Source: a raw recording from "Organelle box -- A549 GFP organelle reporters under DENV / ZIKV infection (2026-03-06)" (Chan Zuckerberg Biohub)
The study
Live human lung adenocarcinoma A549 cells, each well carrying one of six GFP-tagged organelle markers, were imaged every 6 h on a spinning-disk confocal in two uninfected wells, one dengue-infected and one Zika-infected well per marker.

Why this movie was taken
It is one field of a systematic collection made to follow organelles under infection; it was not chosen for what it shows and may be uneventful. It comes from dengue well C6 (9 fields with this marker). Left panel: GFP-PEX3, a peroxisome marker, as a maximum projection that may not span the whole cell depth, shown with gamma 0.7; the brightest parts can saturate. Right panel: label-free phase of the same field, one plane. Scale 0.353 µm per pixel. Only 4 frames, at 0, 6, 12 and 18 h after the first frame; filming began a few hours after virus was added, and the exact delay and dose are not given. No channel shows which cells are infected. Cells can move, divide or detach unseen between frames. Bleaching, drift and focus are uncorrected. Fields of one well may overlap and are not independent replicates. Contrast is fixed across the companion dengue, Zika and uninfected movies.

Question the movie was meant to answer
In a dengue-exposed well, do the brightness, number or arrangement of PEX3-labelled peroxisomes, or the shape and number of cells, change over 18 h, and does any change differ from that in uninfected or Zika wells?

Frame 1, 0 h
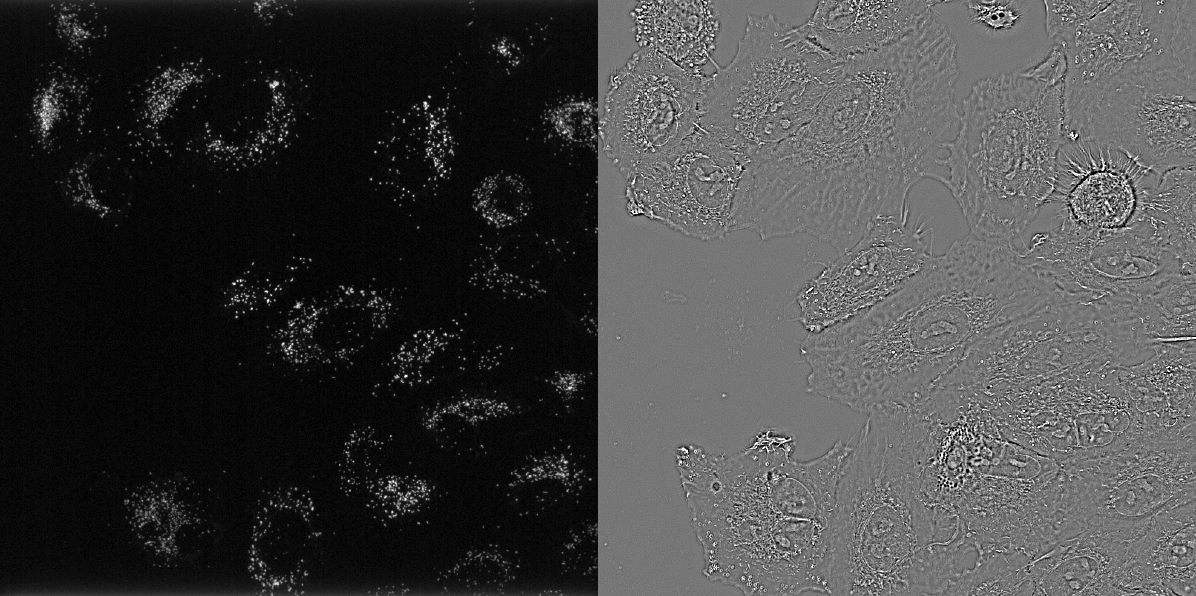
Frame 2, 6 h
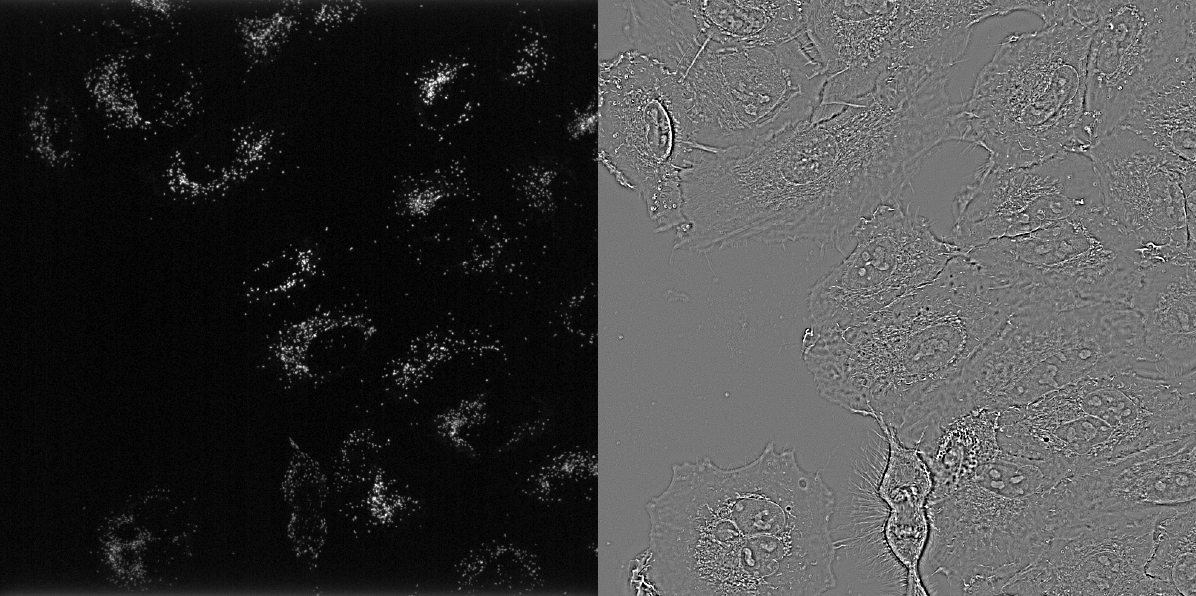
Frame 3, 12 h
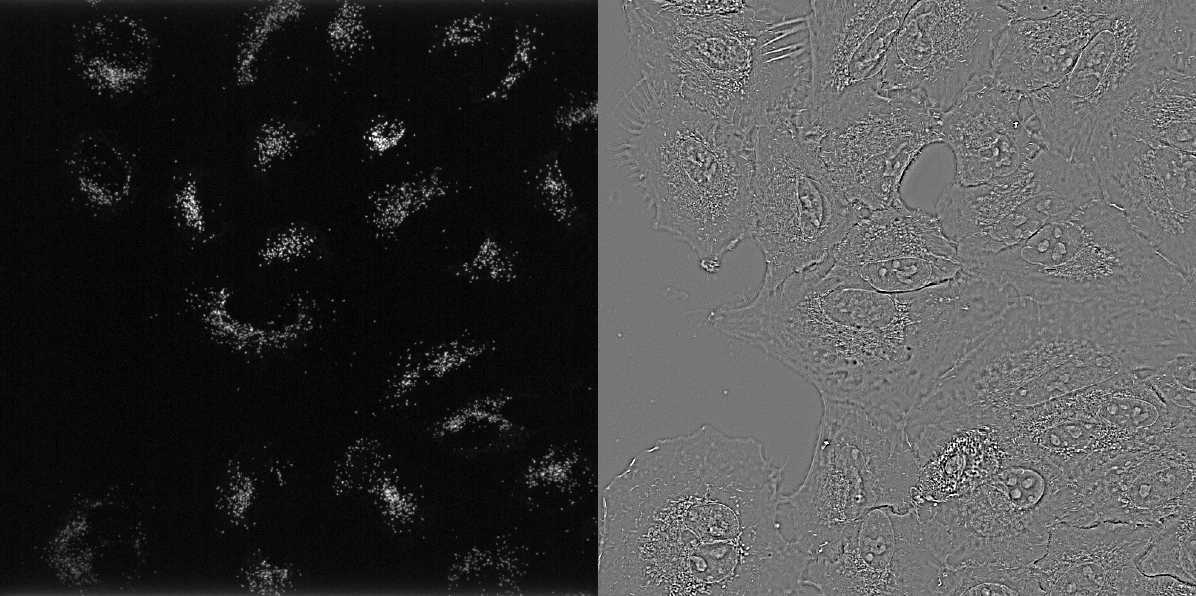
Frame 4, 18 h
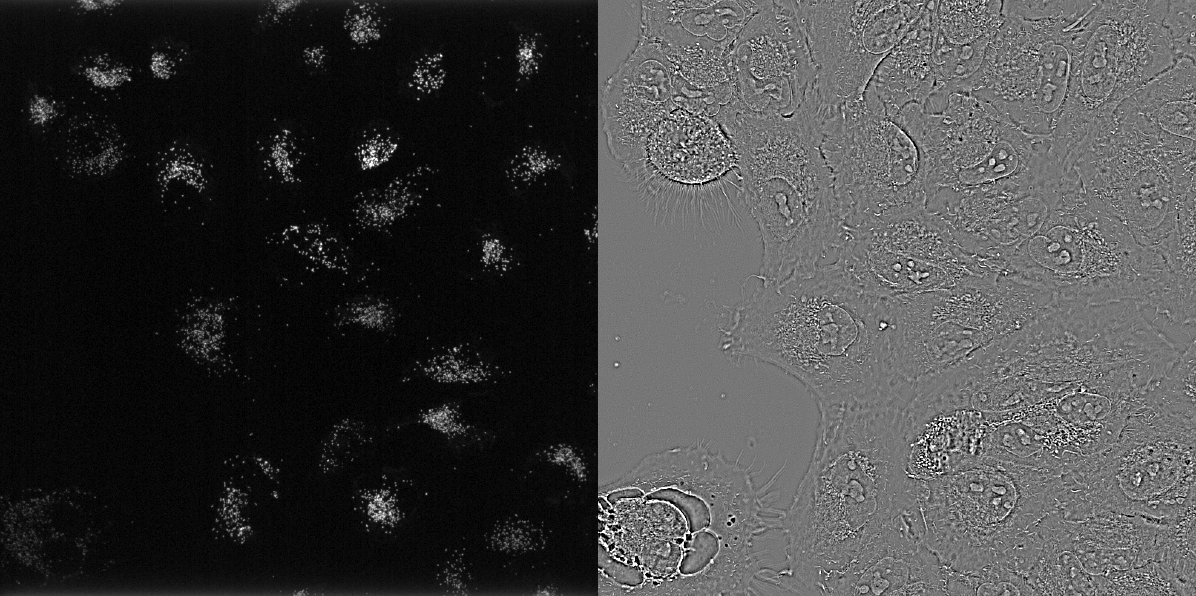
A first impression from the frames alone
Peroxisomes become fewer per cell and gather beside the nucleus while the field's total GFP-PEX3 stays flat. Broad rings and crescents at 0 h give way to compact juxtanuclear patches by 12-18 h. The earlier measurements recorded fewer resolved puncta per population (about 74 to 48), a shorter distance from the population centre (about 9.5 to 6.4 µm) and almost unchanged total signal. The uninfected fields gained 52-66% signal as their cells multiplied. The biological reading is that cells divide while adding few peroxisomes or little PEX3, and that the remaining organelles move toward the centrosome. Other work reports that flavivirus capsid lowers peroxisome number, so a viral effect is plausible. Not proven: there is one dengue well, infected cells are not marked, this field began with wider and richer populations, and dense packing hides puncta.

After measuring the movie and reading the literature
Peroxisomes draw into tighter patches in dengue well
Over 18 hours in 3 of 3 fields from one dengue-exposed well, the peroxisomes of lung cells shrank from wide rings into tighter patches, more than in 2 uninfected fields, but a viral cause is untested and crowding may hide many of the dots that seem to disappear.

Peroxisomes in A549 cells are normally scattered around the nucleus. In this dengue-exposed field, wide rings and crescents of GFP-PEX3 at 0 h become small patches, by eye beside the nucleus, by 18 h. Distance to the nucleus was not measured. Resolved dots fall by a quarter (1385 to 1043) while projected signal stays near level (3936 to 3691), and the radius of each cell's population drops from 8.6 to 6.4 µm. A finer segmentation, which cuts rings apart, reduces this to 9% and shows no fall in dots per population. Of four cells followed by eye, 4 end smaller but only 2 shrink strongly, one of them with a measuring doubt.

The radius falls in 3 of 3 dengue fields and changes significantly in 0 of 2 uninfected fields and 0 of 1 Zika field. The count overstates replication: all dengue fields are one well, and one of them shares cells with the main field. The share of light in crowded patches rises in all three dengue fields (0.24 to 0.38, 0.24 to 0.49, 0.30 to 0.46), partly in Zika (0.34 to 0.42), and little in uninfected fields. An autocorrelation width does not separate dengue from uninfected. Flat total signal is not a dengue trait: another dengue field gains 51%.

That cells contain fewer peroxisomes is not established. Dots per nucleus, counted by eye, fall about a third in 3 of 3 dengue fields and 0 of 2 uninfected ones. Shrinking the 0 h populations in silico to the observed extent hides 14-27% of dots with none removed. Crowding can therefore explain much of the fall, but perhaps not all. A maximum projection also hides stacked dots and does not conserve total signal, so thickening cells could imitate both loss and gathering.

Whether the virus is the cause is untested, because no channel marks infected cells. For their brightness, dengue-well populations begin wider than uninfected ones, so part of the change is a return from an unusual start. Pooled dengue cells end tighter than uninfected ones, but adjusted for signal the main field alone does not.

No paper comes with the record. Flavivirus-linked peroxisome depletion is established, including capsid effects in A549. Hepatitis C gives the nearest pattern, with fewer, relocated peroxisomes and unchanged total volume. Perinuclear viral compartments offer a plausible but untested pull. What remains new is a live time course of compaction in one dengue well. The decisive test is 3D segmentation across several wells with dengue antigen, nucleus and centrosome stains, and PEX3, PMP70 and catalase per infected cell.

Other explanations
1. WELL HISTORY / CELL SHAPE (about 40% main cause): dengue-well cells began flatter and later thickened or repacked; in a projection, thickening alone narrows and stacks dots. For: starting residuals, wide 0 h cells. Against: dengue ends below uninfected in 3 of 3 raw medians; both uninfected fields closed gaps without this change.
2. CELL DIVISION (about 10%): nuclei rise about 20% in the main field, and uninfected1_5 also shrinks slightly. Against: DENV7 shrinks with about 23 to 25 nuclei; uninfected2_3 goes about 26 to 37 with no shrinkage (by eye); signal per population does not fall.
3. TRUE PEROXISOME LOSS (about 30% that it contributes substantially): dots per nucleus fall about a third in 3 of 3 dengue and 0 of 2 uninfected fields, more than simulated crowding. Against: projected signal is kept, and number falls with radius.
4. FOCUS, Z-RANGE, BLEACHING (about 10%): isolated-spot peak falls 6-11% in dengue fields. Against: stable or rising totals, constant though pixel-limited spot width.
5. GFP LEAVING TO CYTOSOL (about 5%): haze lies in patches.
PROCESSING: yes, the maximum projection can lower dot counts when dots stack, and it does not conserve total signal, so 'flat total' is not proof of constant PEX3. Reduced image size limits separation to about 0.7 µm. Gamma was undone and contrast is fixed; neither explains a dengue-only change. Only 4 time points, no averaging.

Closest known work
Nearest in virus and cell line: PMC8874546 (opened): ZIKV capsid lowers peroxisome abundance in A549; it cites reports of fewer peroxisomes in DENV-, ZIKV- and WNV-infected cells and with DENV capsid in A549. Differs: transfected fixed cells, no time course, no gathering in the passages read.
Nearest in pattern: PMC10551450 (opened): HCV moves peroxisomes near replication complexes; number per cell falls (547 to about 204-242), mean volume rises, total volume unchanged. Differs: hepacivirus, Huh-7, days, enlarged tubules.
PMC6678468 (opened): ZIKV cuts peroxisomes 60-70% in primary astrocytes at 48 h and PEX3 protein falls. Differs: other virus, cell and time; projected GFP-PEX3 here does not fall.
PMC13288479 (opened): WNV and ZIKV replication vesicles gather on one side of the nucleus in A549 (WNV about 16% of infected cells at 16 h, 65% at 24 h). Plausible cause only; no peroxisome passage found, not dengue.
PMC10754076 (opened): ZIKV and DENV form perinuclear replication compartments; no peroxisome passage found.
PMC3966871 (opened): DENV2-infected A549 proteome; only LONP2 matched peroxisome words.
PMC5888202 (abstract only): MIRO1 and motors move peroxisomes.
You et al. 2015 is cited in these papers but was not found for reading.
Left as new: only the live time course of compaction in a dengue-exposed well, if viral.

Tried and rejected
Nearest-neighbour distance: no change (1.8-1.9 µm), limited by 2-px peak spacing. Neighbours within 5 µm: no clear trend. Finest population split: hides most of the effect; kept as evidence against. Phase-texture area mask: includes bare area, not used. Autocorrelation half-width falls in dengue (6.4 to 5.7, 6.1 to 5.9, 6.3 to 5.2 µm) and equally in uninfected (7.1 to 5.6, 6.3 to 5.9), so it does not support a dengue-only change. Spot width: weak focus test. Counting DENV7 as an independent field was rejected because it shares cells with the main field. 'Flat total in dengue, rising in uninfected' rejected as a dengue trait because DENV3 rises 51%.

